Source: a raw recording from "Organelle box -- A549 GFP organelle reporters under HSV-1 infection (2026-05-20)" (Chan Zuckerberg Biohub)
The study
Live A549 human lung adenocarcinoma cells, each well carrying one GFP-tagged organelle marker, are left uninfected or given mCherry-tagged herpes simplex virus 1 (HSV-1) at MOI 3 and imaged every 3 h on a spinning-disk confocal.

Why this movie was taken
It is one of 16 fields of infected well B5, in a collection that films different organelle markers with and without virus; 9 fields of uninfected well A5 share this marker. It was not chosen for what it shows. Top left: GFP-RPL36, a ribosome marker, as a maximum projection that may not span the cells' whole depth. Top right: label-free phase, one plane. Bottom left: the virus's mCherry, which fills infected cells, one plane. Bottom right: Hoechst (DNA), one plane. There are 8 frames, at 0, 3, 6, 9, 12, 15, 18 and 21 h after virus was added; 0.349 µm per pixel. Cells can move, divide or detach unseen between frames. Fluorescence is reduced in size and shown at fixed contrast with gamma 0.7, so the brightest parts can saturate; bleaching, drift and focus are not corrected. Fields of one well may overlap and are not independent replicates.

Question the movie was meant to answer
What, if anything, happens to the ribosome marker, the nuclei, the cells and the viral mCherry signal over 21 h after virus is added?

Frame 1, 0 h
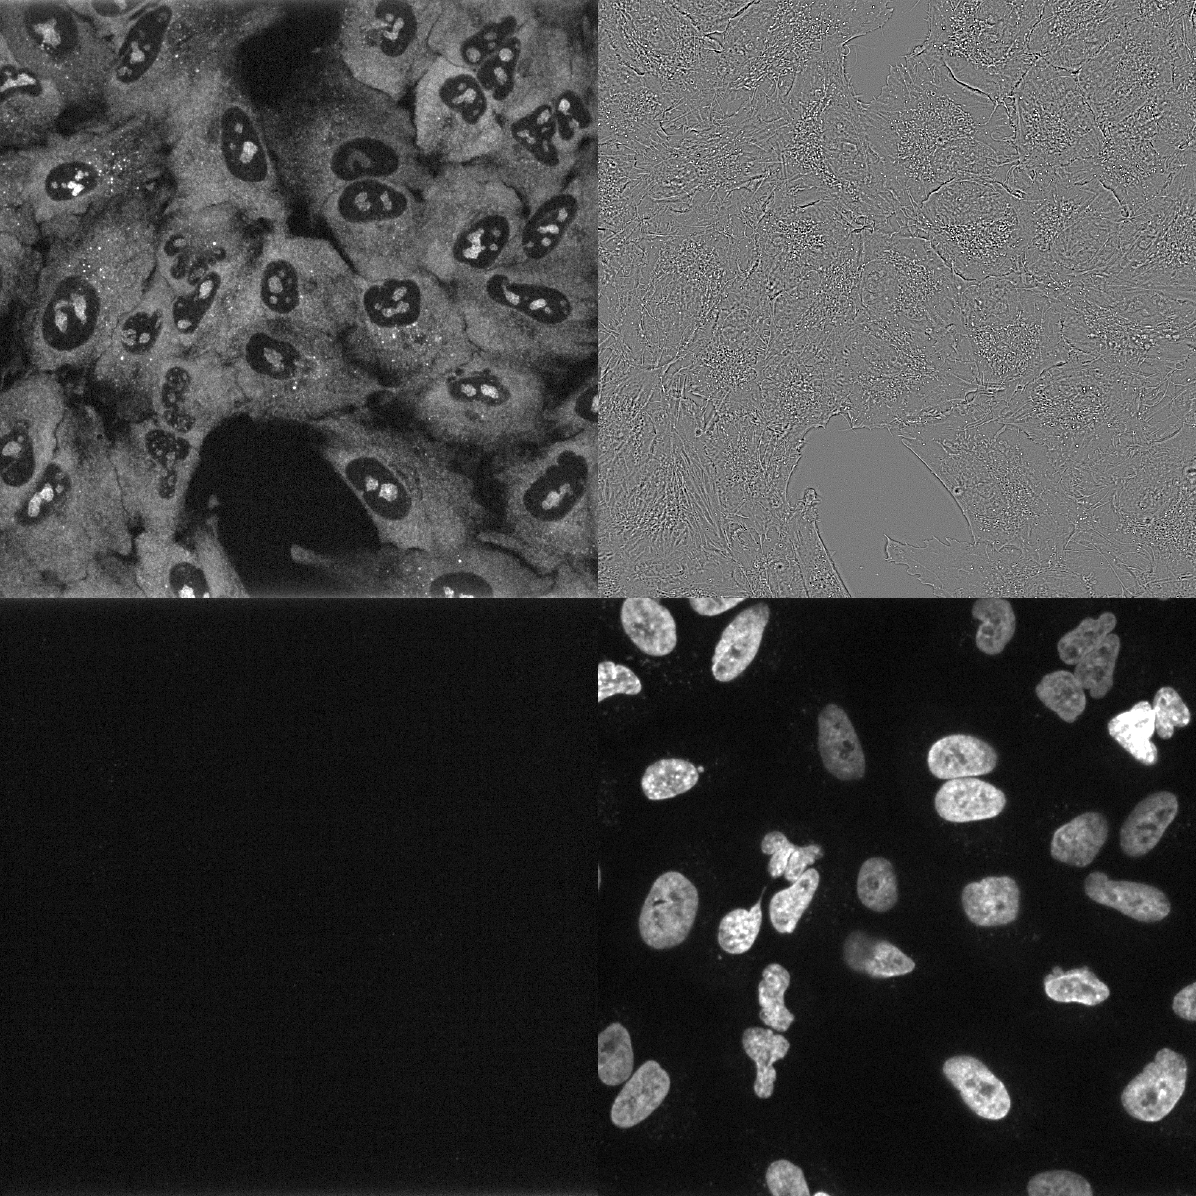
These A549 cells are running the ordinary ribosome production line. RPL36, a protein of the large (60S) subunit, is made in the cytoplasm, imported into the nucleus, assembled onto rRNA in the nucleolus, and exported again in the new subunit. GFP-RPL36 shows both ends of that route: bright, compact nucleoli, usually one to several per nucleus, and an even cytoplasm full of ribosomes. The nucleoplasm between them is dark, as expected if the protein passes through quickly. Some cells also hold small bright cytoplasmic puncta, possibly lysosomes or aggregates of tagged protein.

HSV-1 is known to deliver its DNA into the nucleus, build replication compartments that displace host chromatin, disturb nucleoli, and degrade mRNAs while using host ribosomes to make viral protein. The experiment asks whether ribosome distribution, nuclei and cell shape follow that takeover.

At 0 h no cell shows mCherry above background, as expected before viral genes are expressed. The cells are flat and spread in a nearly confluent sheet with a few bare gaps. Hoechst shows textured chromatin with darker nucleolar holes in many nuclei. Several nuclei are already lobed or fragmented-looking, so such shapes cannot later be credited to the virus by themselves.

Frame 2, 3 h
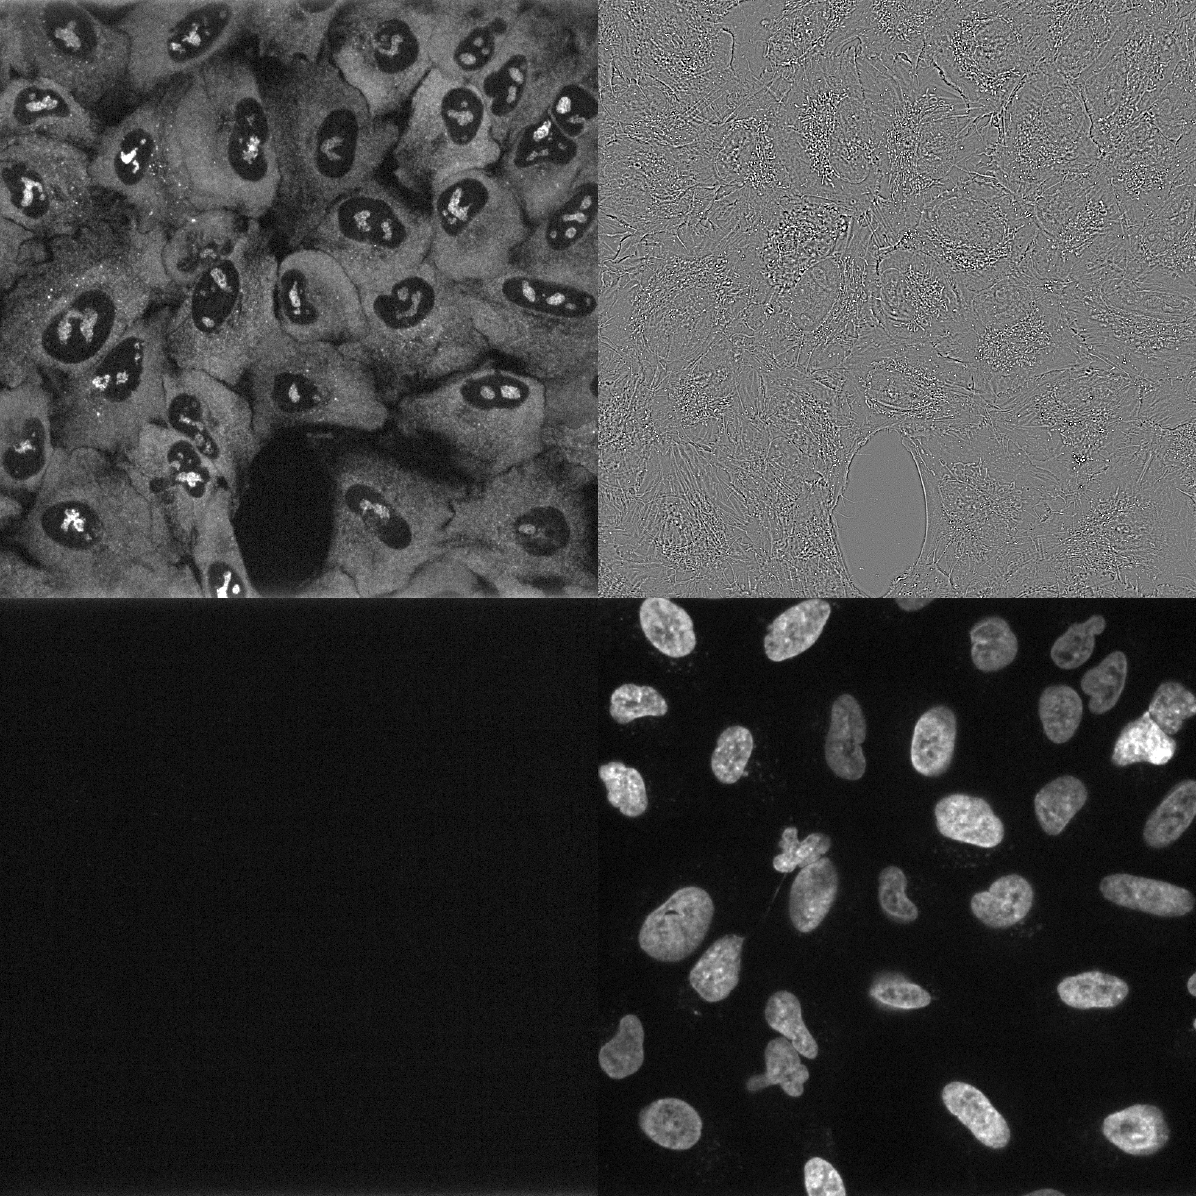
The sheet is still behaving like healthy, motile epithelium, with no sign yet of viral takeover across it. Cells have spread into bare ground: the upper gap has nearly closed, and the lower one has shrunk from about 2,300 to 1,800 µm² within the field, leaving a smooth-edged oval. Two nuclei that were pressed together have moved apart. One exception is a cell near the centre with a lobed nucleus, which has drawn into a small, thick body with dim nucleoli.

No mCherry rises above background. This doesn't rule out infection, because HSV-1 can enter and begin transcription within 3 h, while a reporter must still be made and mature.

RPL36 still fills the cytoplasm and nucleoli, so the ribosome route looks intact. A few nucleoli look brighter or more branched, but typical nucleolar brightness has not risen, and nucleoli in uninfected fields vary at least as much over one interval, so this is no evidence of infection.

Several lobed nuclei have smoother outlines, so these shapes can change. The fine Hoechst thread that trailed from a tapered nucleus at 0 h can now be followed toward the lobed one, probably a chromatin bridge left by an earlier faulty division.

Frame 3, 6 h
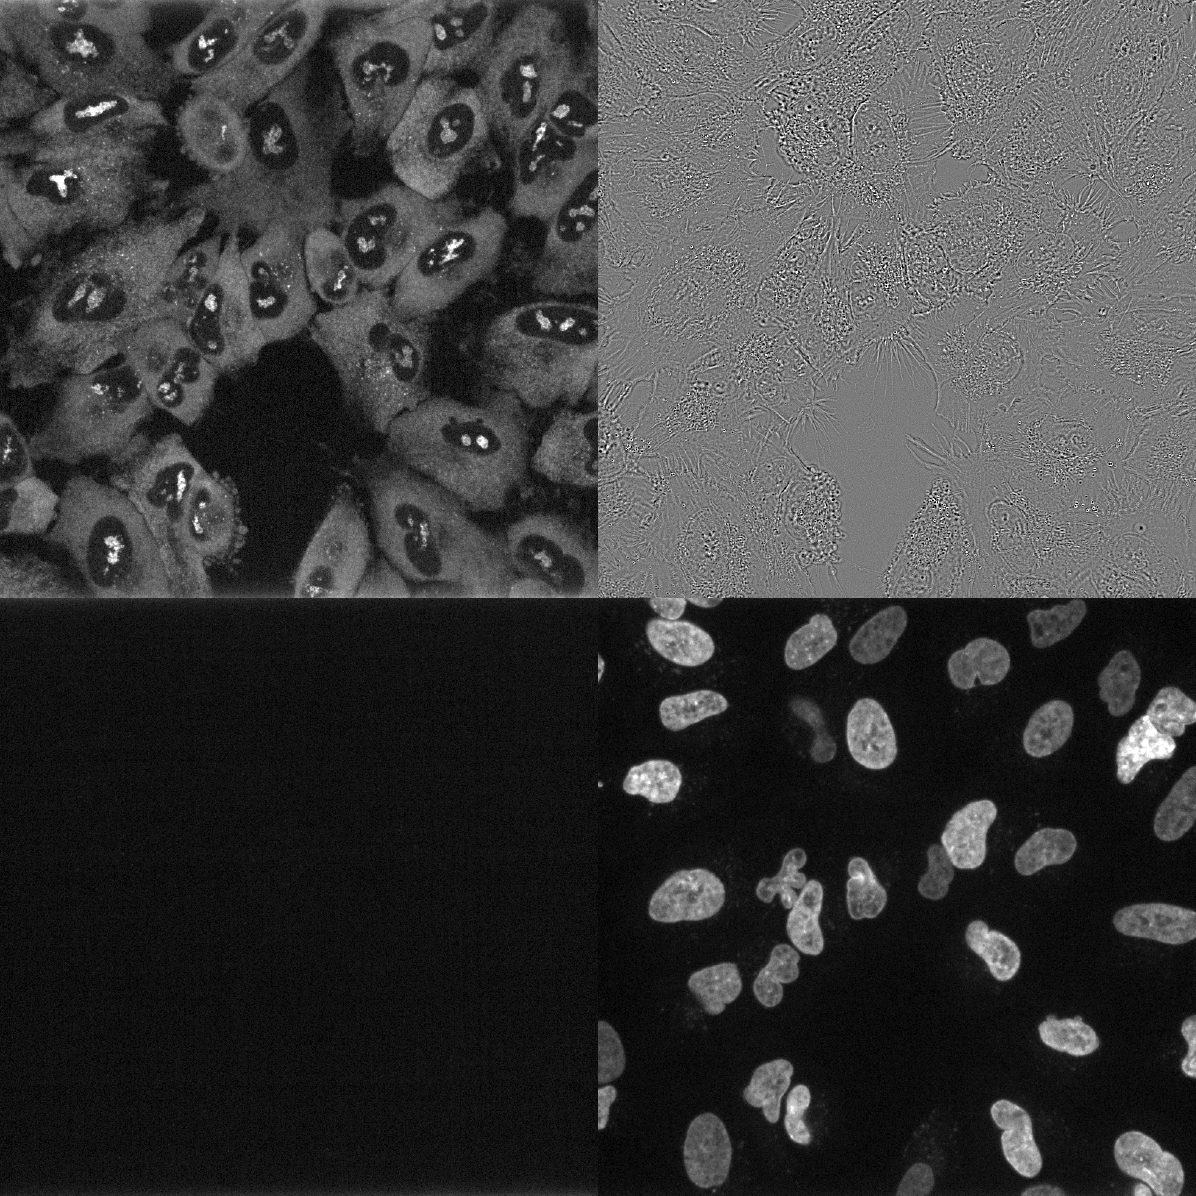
The sheet has changed from spreading to pulling in. Cells that were closing the bare ground have narrowed, RPL36-filled bodies have drawn apart, and the lower gap has lost its smooth rim and widened to about 3,100 µm². In phase, fans of fine radial fibres reach from cell edges toward the gap and neighbours, probably retraction fibres or thin lamellae still gripping the substrate. A few cells look thicker: one near the top has rounded, with a dim, out-of-focus nucleus, and one beside the gap has a blebbed margin. Both keep nucleoli, which argues against mitotic rounding.

Many nuclei are more indented or lobed, as might happen when contracting cells deform them. A few have a brighter Hoechst rim, a possible start of chromatin margination. The chromatin thread is no longer visible.

RPL36 still fills bright nucleoli and cytoplasm, and mCherry remains at background. The uninfected fields compared, filmed on the same schedule, go on closing their gaps over this interval, while another infected field also starts to open. Ordinary movement or imaging stress alone therefore explains this contraction poorly, and early HSV-1 cytopathic effect before detectable reporter is the likelier reading.

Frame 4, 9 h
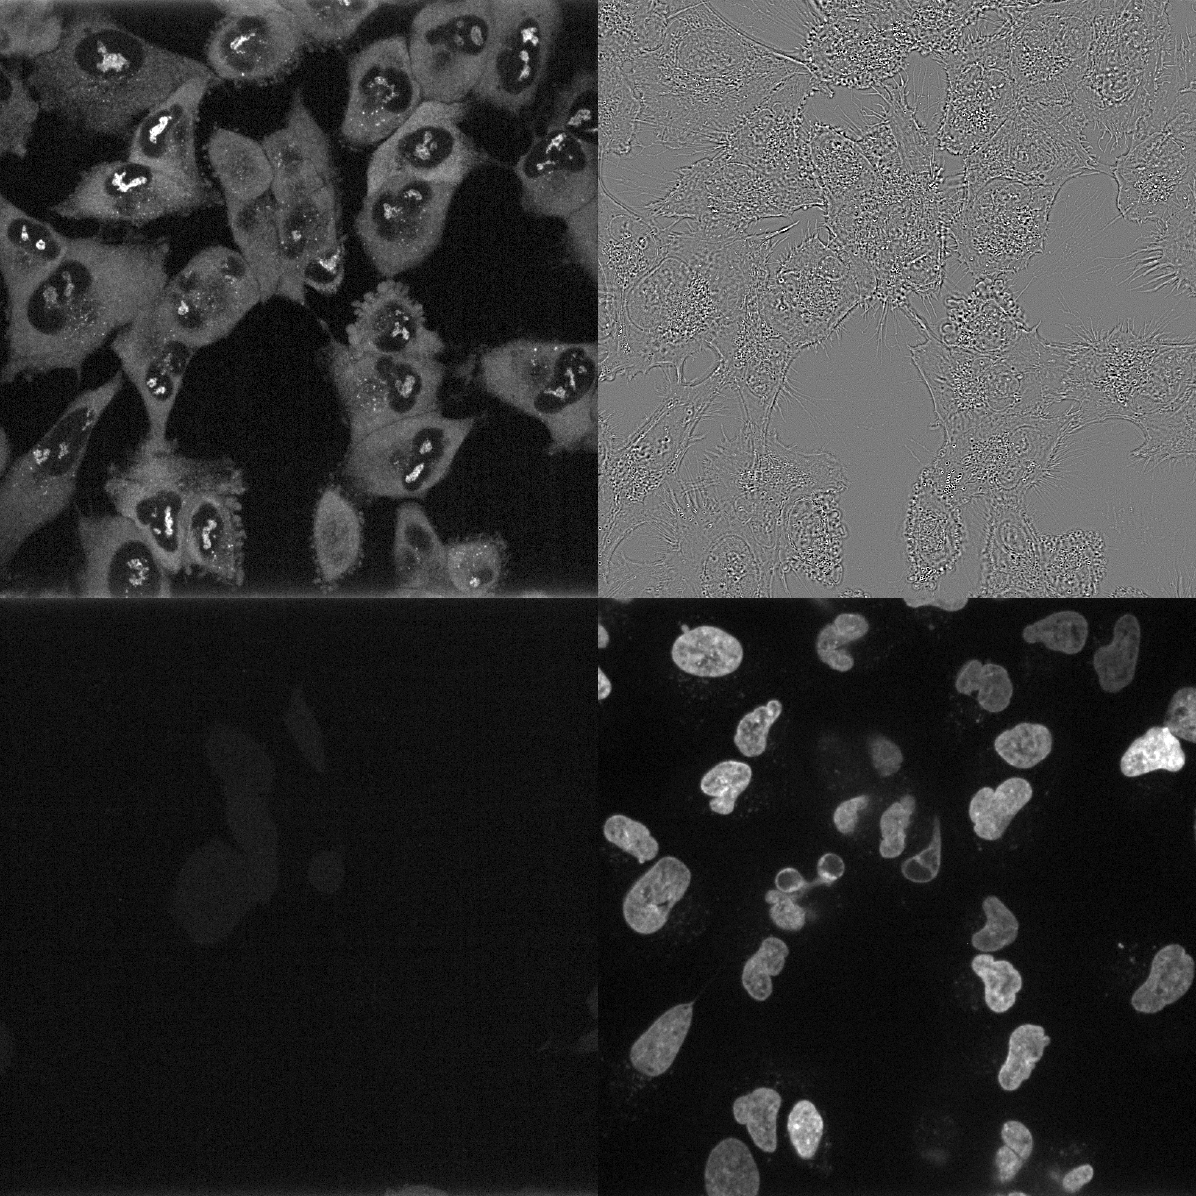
Viral gene expression has become visible, and it has started in only some cells. mCherry now faintly fills a cluster of touching cells near the centre, plus a few at the field edges, while most neighbours stay at background. Cells given the same inoculum are evidently not in step, perhaps because they differ in virus dose or time of entry.

Two of the mCherry-positive cells have hollow nuclear lobes, with Hoechst pushed into thin shells. This fits the known displacement of host chromatin by HSV-1 replication compartments, though dying or already abnormal nuclei could look similar. In several positive cells the RPL36-dark nucleoplasm is hard to see and nucleoli look weaker. These cells are thicker, so cytoplasm projected over the nucleus could explain it.

Contraction has accelerated: gaps have enlarged and opened on both sides, cells taper into strands, and several margins bleb. Many contracting cells lack detectable mCherry but keep bright nucleoli. They may be infected below detection, pulled by neighbours, or stressed.

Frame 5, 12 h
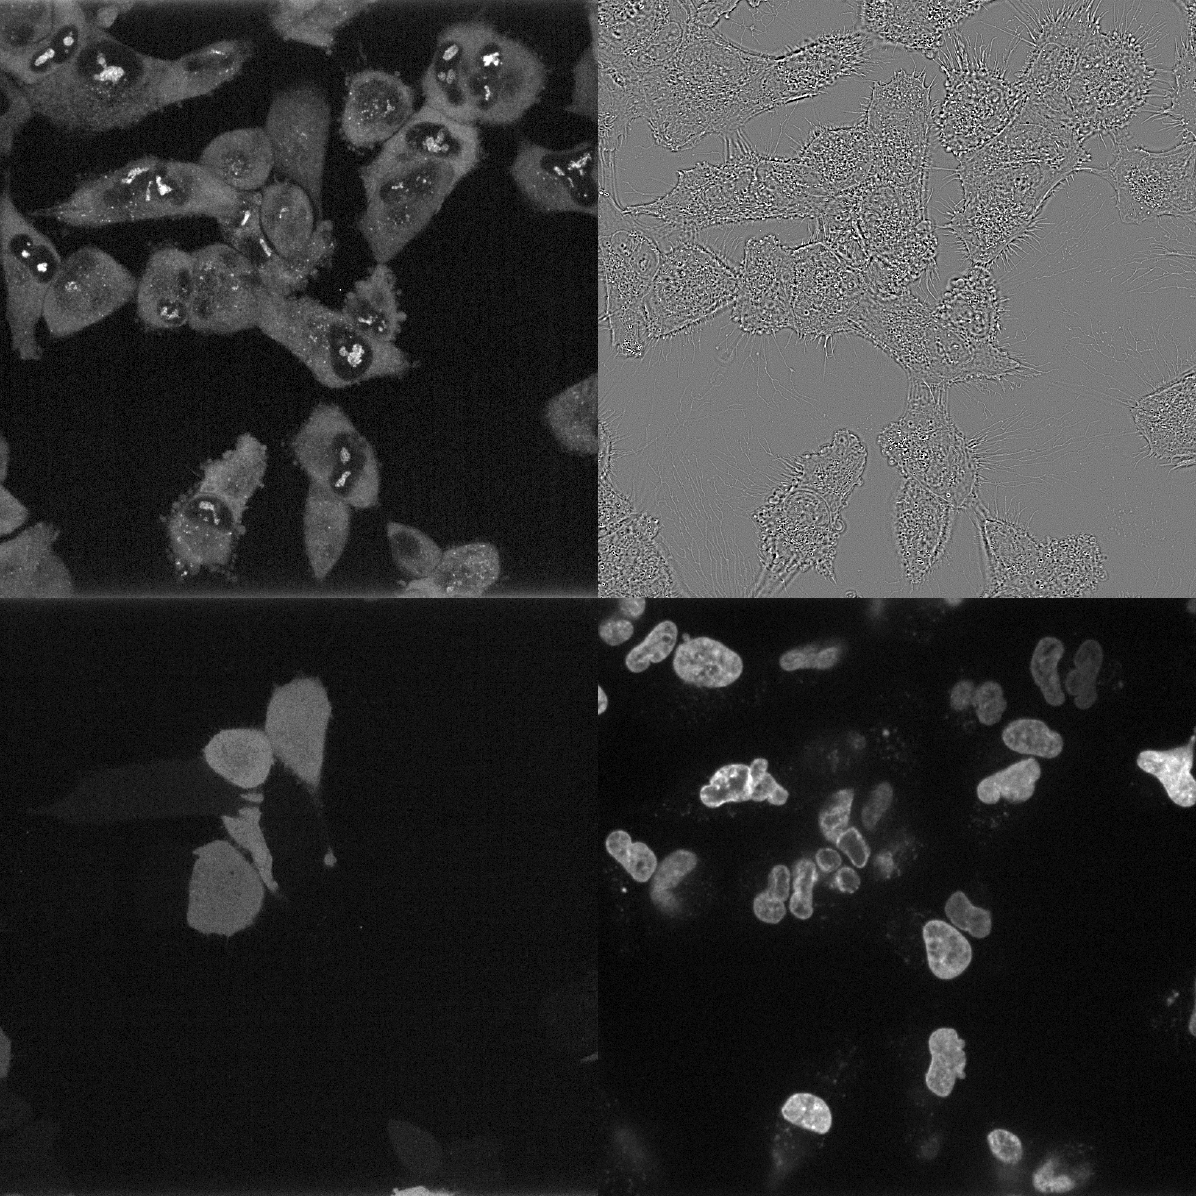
Viral expression has accelerated in the cells that began it: the central cluster's mCherry has gone from barely visible to strong in 3 h. Spread remains limited. One elongated neighbour is newly, faintly positive, along with a few cells at the lower edges.

That neighbour may show an earlier stage. Its RPL36-rich nucleoli are still bright, yet Hoechst is already pushed into bright rims and strands around dark spaces, as expected if replication compartments are expanding. It seems to hold two nuclei in one outline where two cells lay before, perhaps through overlap or fusion. The strongly positive cells mostly have faint or no visible nucleoli and little dark nucleoplasm. Nucleolar RPL36 may therefore fade as infection advances, though rounding still confuses the projection.

The sheet has broken into islands and strands, with cells lost from the lower left by detachment or migration. Fine fibres remain on the bared ground, supporting retraction of once-spread cells. Most contracting cells still lack visible mCherry, so contraction doesn't track reporter level.

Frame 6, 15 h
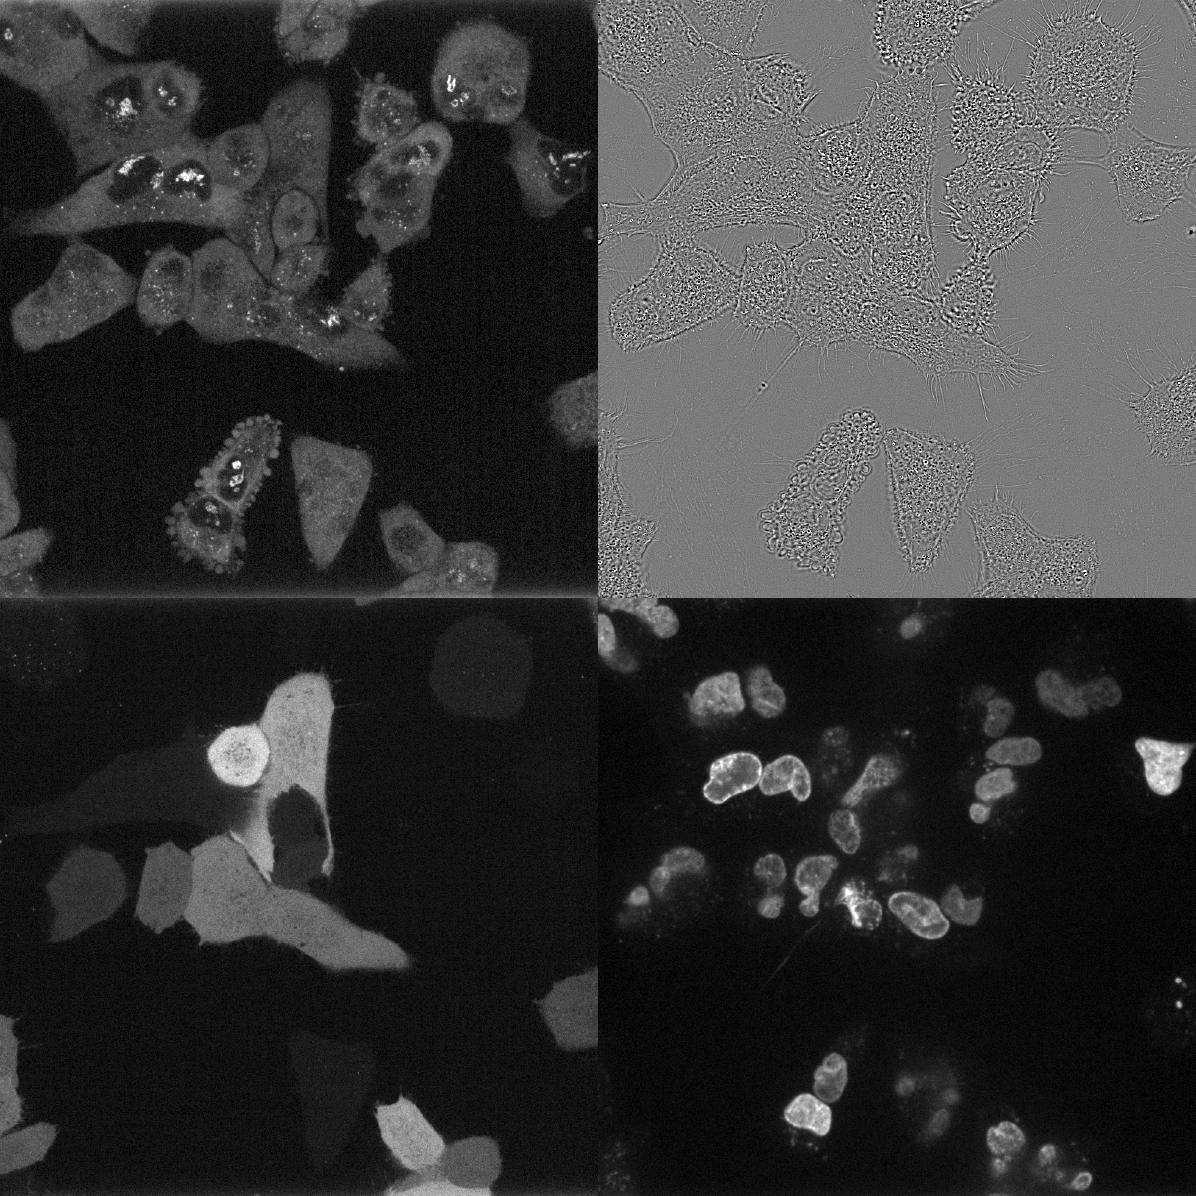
Viral expression has now spread through much of the central island. Cells that were strongly positive at 12 h have brightened, and several negative neighbours, the rounded body at upper right and other cells toward the edges now carry mCherry. Staggered infections switching on, or transmission from neighbours, could explain this.

Fusion probably contributes. The tapered cell beside the cluster went from background to within about a tenth of its bright neighbour's level, with no visible boundary between them. Some HSV-1 variants form syncytia (PMC12499918), and another field of this well shows separate cells becoming one seamless, many-nucleated body, though rapid expression of its own would look similar here. The tapered cell's evenly textured nucleus now has a bright chromatin rim and its nucleolar RPL36 is weaker, while a nearby nucleus has collapsed into bright clumps.

The upper-right body also holds two nuclei in one rounded outline, where two cells with a seam lay at 9 h, and its faint mCherry is even throughout. One nucleus keeps bright nucleoli, while the other's have faded to a dim ring.

The elongated cell still has faint mCherry, strong chromatin rims and bright nucleoli in wide dark nucleoplasm. Chromatin displacement can thus accompany low reporter and precede nucleolar RPL36 loss. An intensely blebbing cell remains mCherry-negative with bright nucleoli, so blebbing still doesn't track expression.

